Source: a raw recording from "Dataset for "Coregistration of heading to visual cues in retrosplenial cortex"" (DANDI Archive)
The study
The authors image calcium activity in posterior dysgranular retrosplenial cortex of awake, head-fixed mice inside a round, air-floated chamber with visual cues on its wall, and ask how this cortex aligns the sense of heading with visual landmarks. Across the collection, heading relative to the wall is changed by a motor, by the mouse's paws or by turning the mouse; local excitatory neurons or incoming axons are imaged.

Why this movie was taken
It is one of many recordings, not chosen for what it shows. A motor turns wall and floor around female mouse SKKS090; the wall has one black cue on a noise pattern. This is the first rotation block, reported as lit. Excitatory neurons express GCaMP6s (Slc17a7-Cre transgenic), brighter when calcium rises with firing. One two-photon fluorescence panel, 1.36 µm per pixel (about 650 µm across). 150 frames, 0.4 s apart, each averaging four raw frames, cover 0 to 59.6 s, timed at 10 raw frames/s as in the paper (the file states about 20). Heading starts at 164°; full turns end at 10.5, 20.8, 30.9, 40.2, 49.1 and 57.9 s. Cue position was not recorded. Sideways motion is corrected, focus shifts and bleaching are not; contrast is fixed, with light smoothing; the picture may be rotated or mirrored.

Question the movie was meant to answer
Does the activity of individual neurons vary with heading relative to the chamber, and is any such pattern repeated from turn to turn?

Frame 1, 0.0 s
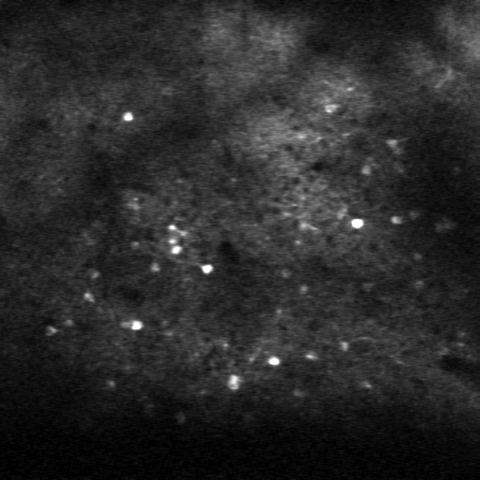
Excitatory neurons of the posterior dysgranular retrosplenial cortex lie here among their own dendrites and axons. From other work, this area receives visual input and thalamic head-direction signals, and some of its cells fire at preferred headings, so it is well placed to tie an internal compass to landmarks. Because the head is fixed while the motor turns wall and floor, vestibular signals of turning should be absent. The moving cue and pattern, and perhaps floor motion under the paws, must supply any heading signal. The test is whether a neuron's calcium rises at the same chamber heading on each of the six turns.

At the outset, at 164°, a sparse set of cell bodies, roughly 15 µm across, stands out strongly, and several dozen more are faint. Around them the neuropil glows diffusely and unevenly, pocked with small dark gaps that are probably quiet somata or their indicator-free nuclei; the larger dark patches are probably blood vessels.

The brightest cells may be firing now, since GCaMP6s reports recent spikes over a second or so, but they could equally express more indicator or be chronically calcium-loaded. One frame shows no tuning: only cells that dim and brighten again with heading would support it.

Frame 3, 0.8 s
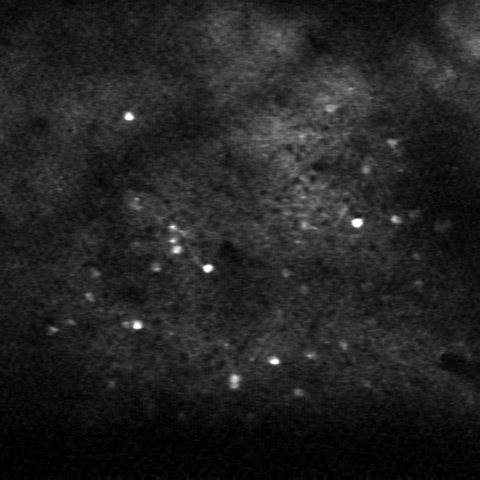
The tissue dims broadly over this first stretch of the turn, and this is probably not a heading response. Neuropil and most of the faint somata lose signal together, starting by 0.4 s, and the neuropil falls by about 17% to much the same extent in every part of the field. A shared fall in background calcium fits that uniformity best, since GCaMP6s decays over about a second. A small change in focal depth could add to it: thin processes toward the field's lower edge fade, while the edge of one probable vessel becomes clearer. Early bleaching is also possible.

The brightest somata barely change, which fits high indicator load or chronic calcium as well as sustained firing, and some may be too bright for the fixed contrast to reveal a change. One faint soma near that lower edge brightens slightly against the general fall, but a focus shift could equally produce that. In 0.8 s the chamber turns only about 30°, too little to show tuning.

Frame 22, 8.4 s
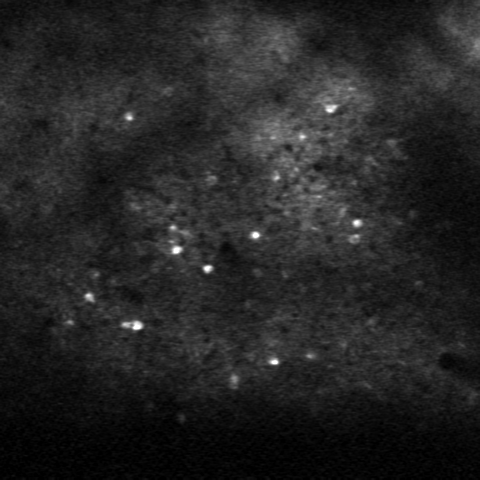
Individual excitatory neurons now raise and lower their calcium at different times, probably because their firing changes as the chamber covers most of its first turn. A soma in the brighter neuropil rises sharply by 2.0 s with part of its process, stays high to about 4.8 s, then partly declines. Another, near the field's centre, is undetectable until it appears by 4.8 s, and strengthens through 8.4 s. Meanwhile one of the initially brightest cells fades by 4.8 s and another after 6.0 s, which weakens the idea that these two were simply chronically loaded.

Staggered rises and falls against fairly steady neuropil are hard to explain by bleaching or a shared calcium change. A focus shift could still contribute: several faint somata vanish, while a ring-like soma, its nucleus probably indicator-free, emerges beside a dimming one. The sequence suits heading preferences, but also arousal, movement or spontaneous firing. Heading has not yet repeated, so tuning remains untested.

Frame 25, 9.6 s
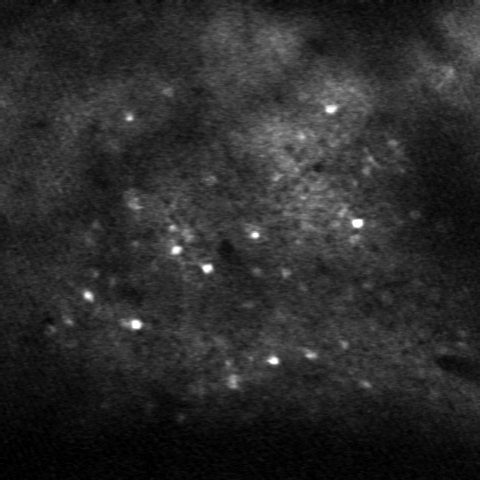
The tissue probably moves in depth as the chamber nears the end of its first turn, and the population probably raises calcium at the same time. From 9.2 to 9.6 s faint somata emerge in many parts of the field and the neuropil brightens by nearly a fifth, with many more cells gaining than losing. A change of plane alone would not be expected to lift neuropil nearly everywhere, so shared activity, perhaps with arousal or paw movement, is likely too. Depth contributes: small cells in the brighter neuropil fade, its dark gaps blur, and the probable vessel near the field's edge changes outline, which calcium would not explain.

The neighbouring pair noted earlier now reverses: the compact soma brightens between 8.8 and 9.2 s as the ring-like one loses its clear rim. Opposite firing could do this, but two cells at slightly different depths fit better, so the compact soma's earlier dimming may also have been partly focus.

The central neuron stays bright to 9.2 s, then dims somewhat, which could be decaying calcium or defocus. If the plane shifts with each turn, perhaps through posture or paw effort, it could mimic heading tuning; the first turn is not yet complete.

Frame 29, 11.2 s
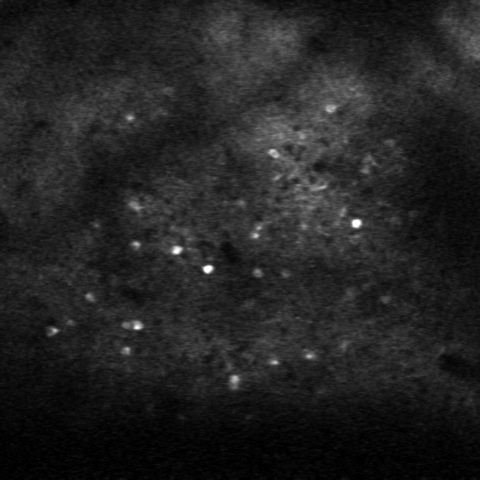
The cortex snaps to a different depth between 10.4 and 10.8 s, as the first turn ends, probably because the mouse changes posture or pushes with its paws. Dark gaps in the brighter neuropil sharpen together, several faint somata fade, and a ring-like soma appears there within 0.4 s. Below, a compact soma dims as its neighbour re-emerges, supporting the earlier view that such a pair sits at two depths.

The central neuron holds most of its brightness to 10.4 s, then drops sharply with this shift, so its loss cannot be read as firing stopping. A soma at the upper edge of the brighter neuropil dims one frame earlier, perhaps from falling calcium. A short process brightens only by 11.2 s, after the jump, so local calcium entry is possible, but continued drift could also reveal it.

Heading has now begun to repeat, but a depth change tied to turning would recur too, so matching brightness alone would not prove tuning.

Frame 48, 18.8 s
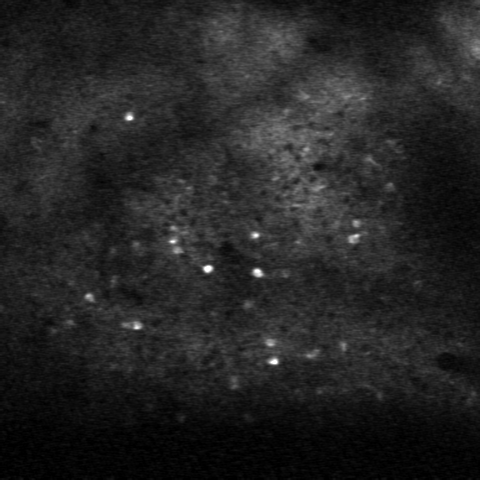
The excitatory neurons change on separate schedules while the tissue also drifts slowly in depth, now four-fifths through the second turn, close to the heading at 8.4 s. Of two neurons near the centre, the lower brightens by 12.4 to 13.6 s and stays bright, while the upper, the one active late in turn one, strengthens again by 15.2 s. A soma far from them, across the dark band, also brightens by 15.2 s and mostly holds. Such sustained rises fit continued firing, but not narrow heading tuning.

Drift probably explains much of the rest. Ring-like somata in the brighter neuropil fade by 15.2 s, its gap pattern changes, and the probable vessel becomes rounder. Beside that neuropil, one of the two most intense somata at the outset loses about two-thirds of its signal from 11.2 to 18.8 s as the ring-like cell below it sharpens. It is the pair that exchanged late in turn one, so its return at a similar heading may be a repeated depth change as well as tuning, and this soma's brightness partly tracks the plane. The other intense neuron, left of the dark central gap, stays bright throughout apart from a modest dip, showing no clear heading preference.

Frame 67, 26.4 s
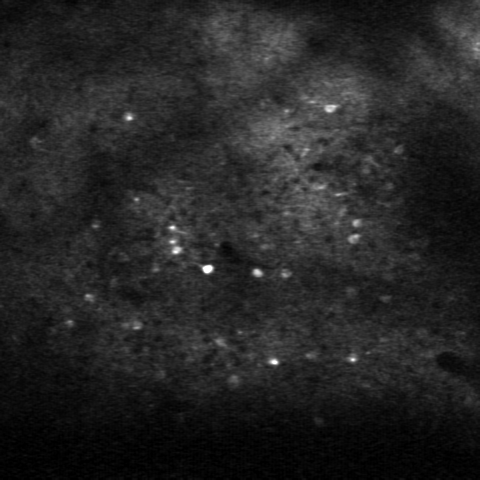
One neuron at the upper edge of the brighter neuropil fires strongly as the second turn ends. Its soma and attached process are barely detectable at 20.0 s, clear at 20.4 s, very bright at 21.2 to 22.4 s, then fade through 24.0 s to a visible residue. A burst followed by slower clearance of calcium fits this time course, as does the shared rise in soma and dendrite. Few other cells change at 20.4 s and the neuropil does not, so a depth change is a less likely cause. This is the neuron that rose by 2.0 s, but there it rose at a heading near 210° and here near 150°, before the turn is complete, and it showed no rise early in turn two. That argues against precise heading tuning.

The upper central neuron dims by 21.2 s and is hardly distinguishable at 26.4 s, nearly 60% through turn three, whereas it was bright by about 46% of turn two. This argues against strict repetition, unless it has left focus. Defocus is plausible: the probable vessel elongates again and a ring-like soma emerges beside the lower central neuron, which declines only partly. The intense neuron left of the dark gap still shows no heading preference, while the one beside the neuropil remains dim.

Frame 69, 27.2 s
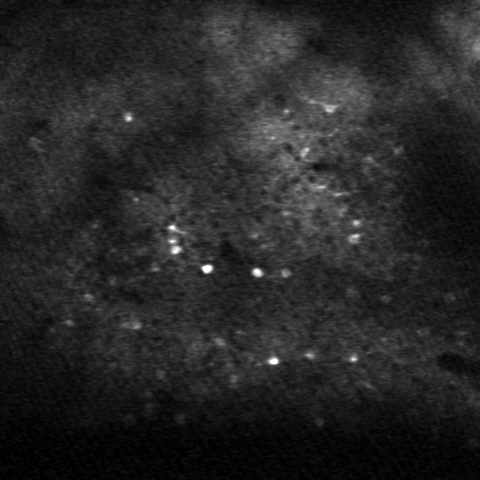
The population probably begins a shared rise in calcium by 27.2 s, about two-thirds through the third turn. After a dip at 26.8 s, the neuropil brightens by about an eighth within 0.4 s, and some somata gain in that step while almost none lose. The lower central neuron is among them, as is a soma between two bright cells farther below. The dark gaps keep much the same pattern, so renewed activity explains these gains at least as well as a change of plane.

A small slip in depth may accompany it. The soma at the upper edge of the brighter neuropil dims between 26.4 and 27.2 s while its attached process holds its brightness and looks sharper. Falling calcium would not readily spare the process, whereas a plane sliding from cell body toward dendrite would. This is the soma that dimmed near the end of turn one, so that loss may also have been partly defocus. Nearby, a small soma emerges by 26.8 s and strengthens.

The intense neuron left of the gap remains steady, and only about 24° of heading has passed, so this interval adds little evidence about tuning.

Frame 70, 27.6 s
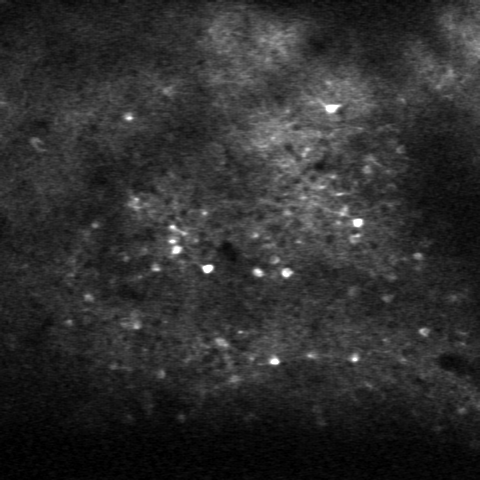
The excitatory population probably surges in calcium together about two-thirds through the third turn, with some change of depth at the same time. Within 0.4 s the neuropil brightens by about a quarter, in near and far parts of the field alike, and about a third of the well-resolved somata gain while almost none lose. A change of plane alone should hide about as many cells as it reveals and should not lift neuropil everywhere, so shared firing is the better explanation. Arousal or paw movement could drive it; in other mouse cortex, locomotion raises calcium in pyramidal neurons (PMC7556878). The probable vessel near the centre stands out more because the tissue around it brightens while it does not.

Depth still contributes. Beside the brighter neuropil, the compact soma more than doubles as its ring-like neighbour dims, the exchange seen late in turn one. It comes here at a heading about 90° earlier, which weakens a heading explanation. The soma at the upper edge of that neuropil returns at high brightness as its long, thin process gives way to a stouter one.

Of two central neighbours, the right-hand cell brightens strongly while the left one eases. An upper third cell appears as a faint ring. Only about 11° has passed.

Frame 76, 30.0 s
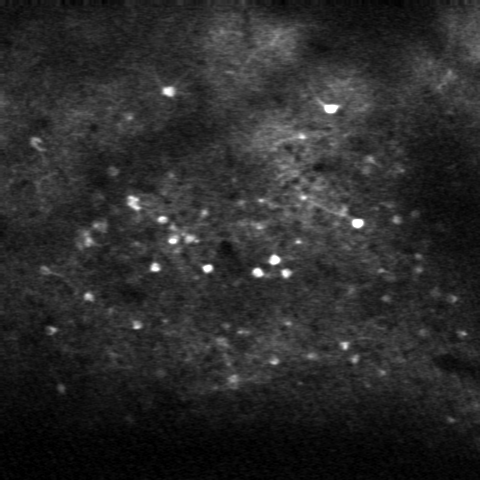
An excitatory neuron near the centre probably fires strongly between about 70 and 80% of turn three. Its soma, the upper cell of a trio, is a faint ring at 27.6 and 28.0 s, brightens at 28.4 s, is nearly solid by 28.8 s and stays bright, while its two neighbours change less. Rising calcium fits this growth over several frames, though a plane moving off its nucleus would also turn a ring solid. It was undetectable throughout turns one and two. The central neuron that was bright then is a different cell, about 44 µm away and now faint. The trio's upper cell therefore has only one late-turn response so far, and none in the first two turns.

Across the dark band, a soma with fine dendrites appears between 27.6 and 28.0 s and holds. So many cells gain in these frames that a population surge, with some change of depth, explains these responses as well as heading does.

The plane probably still drifts: the bright upper soma's process sharpens at 28.0 to 28.4 s, then retreats, and another cell's dendrite becomes clear by 30.0 s. The lowest soma of the cluster left of the dark gap fades by 28.8 s, from clearing calcium or defocus, whereas the compact soma beside the neuropil stays bright.

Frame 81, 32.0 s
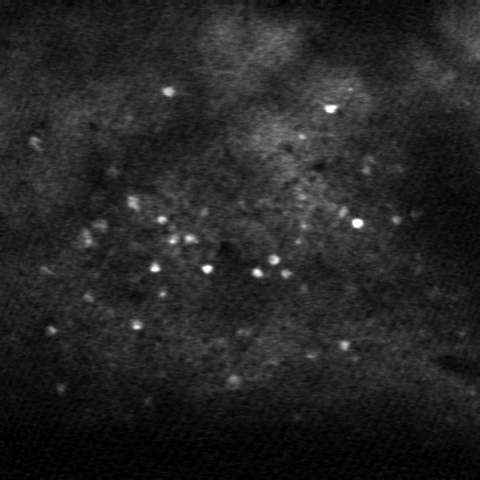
The population's calcium probably clears as turn three ends at 30.9 s and turn four begins. From 30.0 to 32.0 s the neuropil loses about 15%, by similar amounts in all parts of the field, and nearly half of the well-resolved somata dim while few gain. The dark gaps change little, so fading activity after the surge explains most of this better than a new plane. Slow drift may add: the process leading to the intense neuron beside the brighter neuropil fades by 30.8 to 31.2 s while its soma stays bright, and fine dendrites elsewhere disappear.

Against this decline, a small soma below the dark central gap's left-hand neighbours emerges by 30.8 to 31.2 s and persists, and a brighter cell below it strengthens. Renewed firing or entry into focus could explain both. In the central trio, the lower right-hand neuron dims from about 31.2 s, ahead of the upper one, which weakens clearly only by 32.0 s. Staggered calcium clearance is likely, with different depths a possible contribution. The upper neuron's response therefore outlasts the turn, and has no sharp end point for judging heading tuning.

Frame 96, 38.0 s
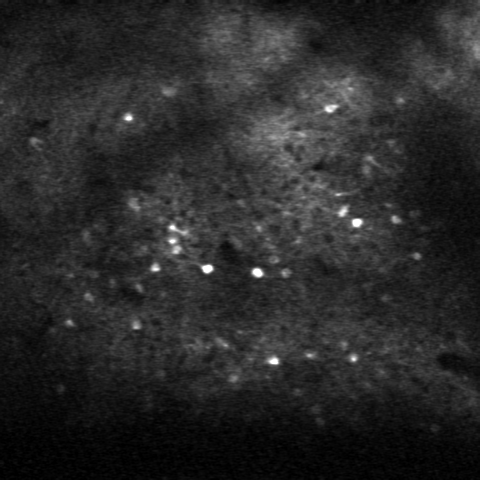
The plane probably moves to another depth early in turn four, several neurons then raise their calcium at different times, and at the end the population begins to surge. Across the dark band, one soma fades by 34.0 s while a neighbour emerges by 35.2 s and is bright by 36.8 s. Such exchanges, along with newly sharp fibres and dark neuropil gaps, fit a depth change, perhaps after a movement.

Below the centre, a soma appears strongly by 35.2 s and holds. A cell left of the dark central gap shows with its process by 32.8 s, then brightens by 35.2 s, while another just below it strengthens at 38.0 s. The staggered gains suggest firing. The last one comes as the neuropil brightens by about a fifth within 0.4 s and almost no cell dims, like the rise in turn three but about 30 to 45° later in heading.

The trio's upper neuron fades by 34.0 to 36.0 s and is still a faint ring at 38.0 s, about 76% through turn four. The visible ring suggests it is partly in focus with low calcium. At the same fraction of turn three it was already brightening strongly, which weakens precise heading tuning, though it could still rise late.

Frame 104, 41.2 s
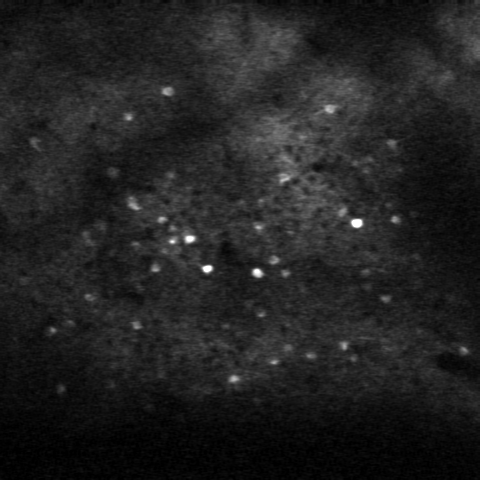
The population surges in calcium late in turn four, and the plane shifts before the turn ends. The neuropil and many somata brighten together to 38.8 s, six times as many gaining as losing. Activity then clears: by 41.2 s the neuropil has lost about a quarter and about half of the well-resolved cells have dimmed.

Depth changes with it. From 39.2 to 40.0 s the dark gaps in the brighter neuropil blur, and the bright cell left of the central gap dims and loses its process. By 40.8 s the gaps and this cell return, while a ring-like soma appears in the neuropil. Near 40.0 to 40.4 s cells appear and vanish in more balanced numbers, as a change of plane predicts. Turn one ended with a similar surge, blur and snap-back. Across the dark band, one soma has brightened and its neighbour has dimmed, reversing their early-turn-four exchange.

A soma within the cluster left of the gap brightens by 38.4 to 38.8 s and stays bright after the gaps sharpen, so firing is likely. Another, above the cluster, rises at 38.4 s and fades by 40.4 s, like a burst.

The trio's upper neuron peaks at 38.8 s, about 86% through turn four, nearly as bright as in turn three. However, it rises in the same frames as dozens of others, so it supports a shared event as much as heading tuning.

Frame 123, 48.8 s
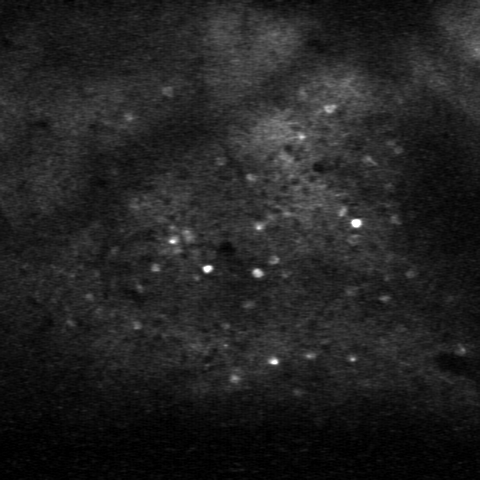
The cortex probably slides slowly out of depth through most of turn five and partly returns as the turn ends. The soma at the upper edge of the brighter neuropil gives way to its fine process by 43.6 s and reappears from 47.6 s. The intense neuron beside that neuropil loses about half its signal by 46.8 s, about 73% through the turn, as its ring-like neighbour sharpens beneath it, then recovers by 47.6 to 48.8 s. The same pair exchanged in turns one to three, so this cell is a gauge of depth as much as of activity.

The return at 47.6 s comes with a weaker population rise: the neuropil brightens by nearly a tenth and several times more cells gain than lose. Firing probably contributes elsewhere too. One bright cell left of the dark gap dims by 42.4 s and stays dim after the plane returns, whereas a soma near the lower margin brightens by 44.8 to 46.4 s and stays bright.

The trio's upper neuron fades by 44.8 s and reappears modestly at about 83% of turn five, again late. Because this coincides with refocusing and with the shared rise, either explains it as well as heading tuning.

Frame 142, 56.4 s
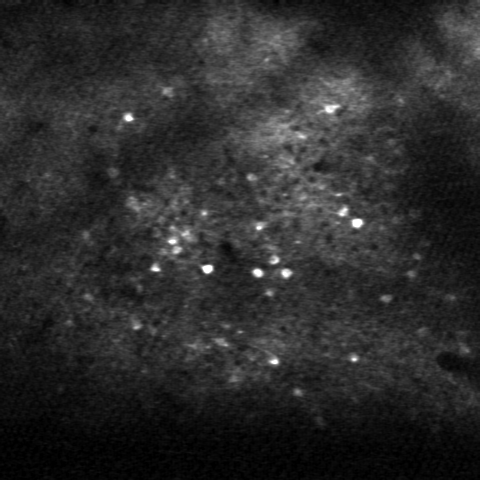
The population surges again about 77 to 82% through turn six. Between 55.6 and 56.4 s the neuropil brightens by about a third and some 40% of the well-resolved somata gain, while almost none lose. The trio's upper neuron, dim or barely visible from 51.2 to 55.2 s, brightens with them, as its right-hand neighbour goes from nearly undetectable to very bright. The left-hand cell changes little. The upper neuron has now gained late in turns three to six, but each gain falls within a shared rise, so it is not independent evidence for heading tuning. Arousal or movement could drive such surges. Depth contributes: the probable vessel's sharper outline and a newly visible dendrite near the lower margin show that the plane has shifted.

Earlier, individual firing is easier to separate. A soma across the dark band strengthens from 51.2 to 52.8 s and stays bright, probably through continued firing. One beside the brighter neuropil gains by 50.0 to 52.8 s, then fades by 55.2 s, like a slow calcium transient. The soma at that neuropil's upper edge fades and returns repeatedly, fitting wavering focus.

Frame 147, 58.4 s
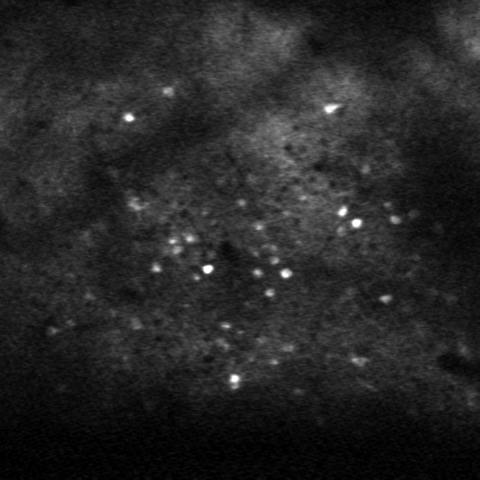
The surge subsides as turn six ends, and the cortex makes a brief depth excursion. At 57.2 s the gaps in the brighter neuropil blur, blurred somata appear across the field, and the bright cell left of the central gap dims; by 57.6 s gaps and cell are back. In that last step about as many somata gain as lose, which fits a change of plane and contrasts with the one-sided rise at the start of the surge. In turns one and four, too, a shared rise was followed by a blur and snap-back within about 1 to 2 s, so the mouse may make the same movement each time.

The central trio helps separate calcium from focus. Its right-hand cell dims at 57.2 s and recovers. The upper cell recovers only in part at 57.6 s, and both it and the left-hand cell then keep fading through 58.4 s, after the plane has largely returned. Clearing calcium fits this. It supports real activity in the upper cell, though not heading as its cause, and slow drift remains possible.

Near the lower margin, one soma becomes very bright by 57.6 s and stays so while its neighbour stays dim. A burst is plausible, but the return is incomplete, and cells at two depths would exchange similarly.

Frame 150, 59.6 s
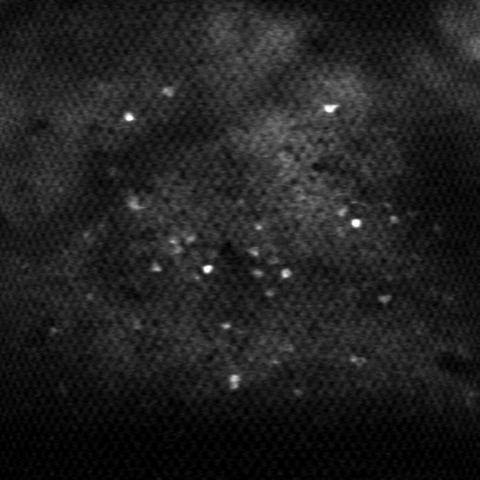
The population's calcium probably keeps falling early in the seventh turn, with some drift in depth. By 59.6 s the neuropil has lost about a sixth, by similar amounts across the field, and many faint somata have weakened while few gain. That fits activity clearing after the surge at least as well as a new plane. The probable vessel near the centre changes outline, so depth may contribute, but regular pickup noise from 58.8 s makes fine neuropil texture unreliable. Near the lower margin, the bright soma dims as its neighbour emerges, which favours two depths over the burst suggested earlier.

Beside the intense neuron at the neuropil's edge, which holds fairly steady, a soma fades stepwise from 58.4 to 59.6 s; calcium clearance fits, though defocus could contribute. Just right of the vessel, a soma brightens by 59.2 s against the general decline, from firing or entry into focus.

The trio's upper neuron fades further with the rest. Its late-turn rises follow the shared surges, were absent in turns one and two, and vary in timing and size, so these six turns do not establish repeatable heading tuning in this cell.

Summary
Retrosplenial excitatory neurons probably combine visual landmarks with head-direction input, and GCaMP6s reports their firing through calcium over about a second. With the head fixed, the moving wall and floor must supply any sign of turning. Over six turns, a sparse, changing set of neurons raised calcium on separate schedules. One fired strongly in soma and process from 20.4 s, peaked at 21.2 to 22.4 s, then cleared through 24.0 s. Others rose at 35.2 to 37 s and 50.0 to 52.8 s.

Over this lay shared surges, strongest at 27.6, 38.0 to 38.4 and 56.0 to 56.4 s and weaker at 9.2 to 9.6 and 47.6 s. In the strong ones the neuropil brightened by a quarter to a third across the field, and ten or more times as many cells gained as lost, so shared firing is likely, perhaps with arousal or movement. The cortex also moved in depth, slowly and in jumps (10.4 to 10.8, 39.2 to 40.4 and 57.2 to 57.6 s), where similar numbers of cells appeared and vanished and dark gaps changed.

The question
The movie answers this only partly. Individual neurons do vary during the turns, but repeatable heading tuning is not established. What recurs is the shared surge, late in turns one and three to six (about 92, 68, 76 to 81, 83 and 77 to 82% of the turn) but absent in turn two. In another recording from the same mouse, similar surges came at widely spread headings, so heading need not set their timing. The upper cell of the central trio, undetectable in turns one and two, brightened late in turns three to six, but its repetition disappears once the shared signal is removed. A better candidate is a small cell beside the central neuron that was bright early. It brightened late in the same five turns, and its repetition survives that removal, but it is one of many cells tested and depth affects it. The neuron at the neuropil's upper edge argues against precise tuning: it rose near 210° in turn one and near 150° at the end of turn two. Depth-corrected traces plotted against heading over many turns are needed.

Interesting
1. In turns one, four and six a surge was followed within about 1 to 2 s by a depth jump. The mouse may brace or step, and the same movement may arouse the cortex. Axial shifts of several micrometres can occur in head-fixed, behaving mice (PMC7318612), and locomotion raises pyramidal calcium elsewhere in cortex (PMC7556878). Confidence is fairly high that both surges and shifts occur, low for the cause. Filming paws, posture and pupil, with a structural marker, would test it.

2. In the small cluster left of the central gap, the lower soma is bright at 0.0, 11.2 and 27.6 s but much dimmer after 28.8 s. Its neighbour about 24 µm away brightens near the end of turns three, four and six, and weakly in turn one. Active membership may shift through adaptation or drifting responses. Confidence is low, because depth could exchange them. Volumetric imaging over many turns would separate these.

3. Two somata look intense at the outset, but only the one left of the gap stays so in nearly every view. The other, beside the brighter neuropil, fell to about a quarter by 20 s and returned at 27.6 s, opposite to a ring-like neighbour, so it mostly reports depth. The steady cell may fire persistently or be overloaded with indicator or calcium, and saturation may hide changes. Unclipped imaging, checks for indicator in the nucleus and targeted electrical recording would help.

